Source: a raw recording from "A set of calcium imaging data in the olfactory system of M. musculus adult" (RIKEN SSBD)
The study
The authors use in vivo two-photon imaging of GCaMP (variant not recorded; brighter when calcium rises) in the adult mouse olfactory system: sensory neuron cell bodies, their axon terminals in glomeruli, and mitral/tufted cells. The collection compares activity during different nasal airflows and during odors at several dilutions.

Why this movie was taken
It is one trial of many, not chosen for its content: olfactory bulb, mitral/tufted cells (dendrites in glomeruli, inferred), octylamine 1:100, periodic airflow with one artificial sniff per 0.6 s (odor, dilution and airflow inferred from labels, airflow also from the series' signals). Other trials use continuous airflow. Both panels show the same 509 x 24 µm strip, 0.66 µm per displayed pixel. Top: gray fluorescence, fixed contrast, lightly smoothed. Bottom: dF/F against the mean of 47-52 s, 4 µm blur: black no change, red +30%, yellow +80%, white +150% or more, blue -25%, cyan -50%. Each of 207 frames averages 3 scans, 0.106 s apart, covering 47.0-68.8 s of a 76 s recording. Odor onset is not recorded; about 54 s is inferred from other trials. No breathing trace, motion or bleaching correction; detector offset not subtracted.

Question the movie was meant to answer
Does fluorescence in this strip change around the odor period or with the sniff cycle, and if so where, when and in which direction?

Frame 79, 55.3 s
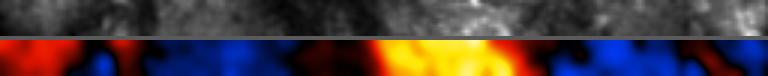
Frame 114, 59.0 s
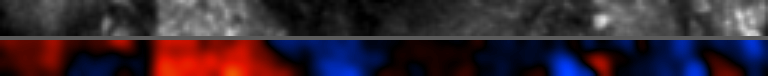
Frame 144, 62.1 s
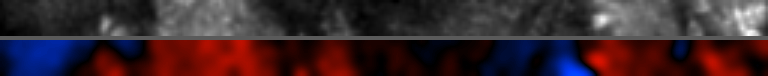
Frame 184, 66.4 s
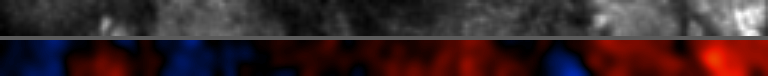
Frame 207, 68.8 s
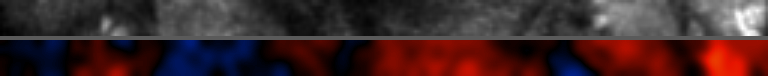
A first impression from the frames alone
The post-odor rebound splits one apparent glomerulus into two halves. Seen: before and early in the odor this glomerulus brightens fairly evenly. In its rebound, the side toward mid-strip (about 40 µm wide) stays clearly raised at 62.6, 63.2, 63.7 and 64.4 s, while the other side is weaker or near baseline. At 66.3-66.4 s the half toward the dim tissue is the one lying deeper below baseline. The notes treat the rebound as a single plateau. Established: sister mitral/tufted cells share receptor input but can differ in inhibition and timing. Inference: the aftereffect may be set by local interneurons or by separate tuft groups rather than by shared sensory input. Alternatives are two abutting glomeruli that both respond to airflow and odor, suppression spreading from the dim tissue, or a tilt in depth.

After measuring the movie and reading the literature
Post-odor glow splits a glomerulus along one line
After an odor ends, one side of what looks like a single ball of nerve endings in the mouse smell centre stayed clearly brighter than the other in three of four recordings of the same strip (only marginally in the fourth), although both sides had followed the sniffs and the odor almost alike.

What is untested comes first: no anatomical label, no depth stack, no manipulation, and only one odor, one strip and one structure. Whether this is one glomerulus or two, and what causes the split, cannot be decided here.

What is seen: a bright mottled glomerulus-like structure about 84 um wide follows each artificial sniff, responds strongly to octylamine, and then carries a slow afterglow. In 3 of 4 movies the afterglow is clearly stronger on the side facing mid-strip: 22 vs 10% in this movie, 38 vs 26% and 43 vs 28% in the two continuous-airflow trials. In those three, every whole-sniff bin exceeds the largest baseline difference (5/5 each). The fourth movie hardly rebounds; its difference (0.037, 3/5 bins) is no more than surrounding tissue could give.

The side with more afterglow is not simply the more responsive side. Odor amplitudes of the halves are within about 9%, sniff phase under periodic airflow agrees within about 10 ms, and in periodic trials the weaker-afterglow side responds slightly more to odor. In the continuous trials, however, rebound and odor maps are similar in fine pattern (correlation 0.71-0.77).

After removing the common signal fitted before odor end, an unrestricted search puts the best single step at x 198-201, about 132 um, in 4 of 4 movies, with R2 0.60-0.78. Another glomerulus run through the same steps gives smaller, unmatched steps.

Could the processing have made it? Each frame averages 3 scans, and 0.6 s bins keep the split. Measured drift gives only 0.013. Offset changes do not alter the sign; saturation is negligible. Surrounding light could supply up to about a third of the effect in the three clear movies. Axial motion cannot be measured. Common-mode removal can create negative correlations across a line, so the location, the raw dF/F and the repetition are the evidence.

Against a clean two-half picture: the raised side is patchy and peaks near x 245; in this movie edges at x 237 and 258 are as strong; a weaker form of the line exists at baseline in both periodic trials; the late undershoot difference is present in this movie only.

Inference: tuft groups of sister mitral/tufted cells with shared input but different inhibition or persistence would fit. So would two touching, similarly tuned glomeruli or a mixed one, about 5% of normal glomeruli at the axon level. The nearest opened paper, PMC6597857, reports timing diversity among sister tufted cells. What remains new is a spatial line through the tuft signal revealed mainly after odor, in this one structure. The likely source paper could not be opened. A sensory-axon label with a z-stack, and other odors, would decide.

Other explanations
1. Two abutting glomeruli or mixed sensory input (about 0.38). For: fixed line, extra edges; mixed glomeruli are about 5% in normal mice, 25% in OMP-null mice. Against: both sides follow airflow and odor nearly alike. Not excluded.
2. Out-of-focus light or spreading suppression (about 0.07). A model using L plus six surrounding regions, fitted before offset, predicts R-L of 0.046, 0.035, 0.008 where 0.121, 0.114, 0.133 is seen (Per4, Con2, Con1), so up to about a third could be surround; for Per3 it predicts 0.056 against 0.037, i.e. all of it. Even fitted to all times it gives 0.070-0.087 for the three. The dim end alone predicts L at +23, +36, +43% against +10, +26, +28%.
3. Motion or depth (about 0.05). In-plane drift of the structure is at most 0.55 px, has the direction that would raise R, and yields R-L of only 0.013. Axial motion is not measurable.
4. Detector offset, saturation, scaling (about 0.03). Offsets from -3 to +6 units change Per4 R-L only from 0.105 to 0.166 and never its sign; saturated pixels at most 0.1%.
5. Sniff-phase aliasing: excluded by whole-sniff bins.

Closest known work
Nearest: PMC6597857 (passages opened): same - different inhalation-linked timing among sister tufted cells of one glomerulus; differs - cell bodies, single inhalations. Left as new: a spatial line through the tuft signal that shows mainly after odor offset, in 3 of 4 trials of one structure.
PMC5890244 (passages opened): same - sister mitral/tufted cells of the M72 glomerulus differ in excitation and inhibition; differs - spikes, no tuft map; no odor-offset result seen in the passages read.
PMC6265328 (passages opened): same - contiguous microdomains inside one glomerular outline; differs - sensory axons, defined by odor tuning, due to mixed receptors.
PMC3578271 (passages opened): same - OFF responses in the glomerular layer; differs - juxtaglomerular cell bodies.
PMC8059884 (passages opened): same - slow post-odor decays in glutamate input that tracks mitral/tufted calcium; differs - compared between glomeruli in the passages read.
PMC8127944 (passages opened): says heterogeneity within a glomerulus was not examined.
PMC6175855 (passages opened): one-glomerulus physiology; no neuropil split in the passages read.

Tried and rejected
Single-frame sniff aliasing; drift (registration, synthetic shifts, measured-size shifts); dim-end leakage; six-region surround model (rejected for 3 movies, not for Per3); detector offset and saturation; sniff-phase difference (periodic trials only; continuous trials have no baseline rhythm). My first step search was restricted to x 180-222; the unrestricted search gave the same place with lower R2. Rebound pixel maps correlate 0.92 between Con trials and 0.70-0.80 between Per4 and the others, but only 0.31-0.34 between Per3 and Con. In the Con trials rebound and odor maps correlate 0.71-0.77, so there part of the fine pattern is shared with the odor response. The last two searches failed, allowance used up.

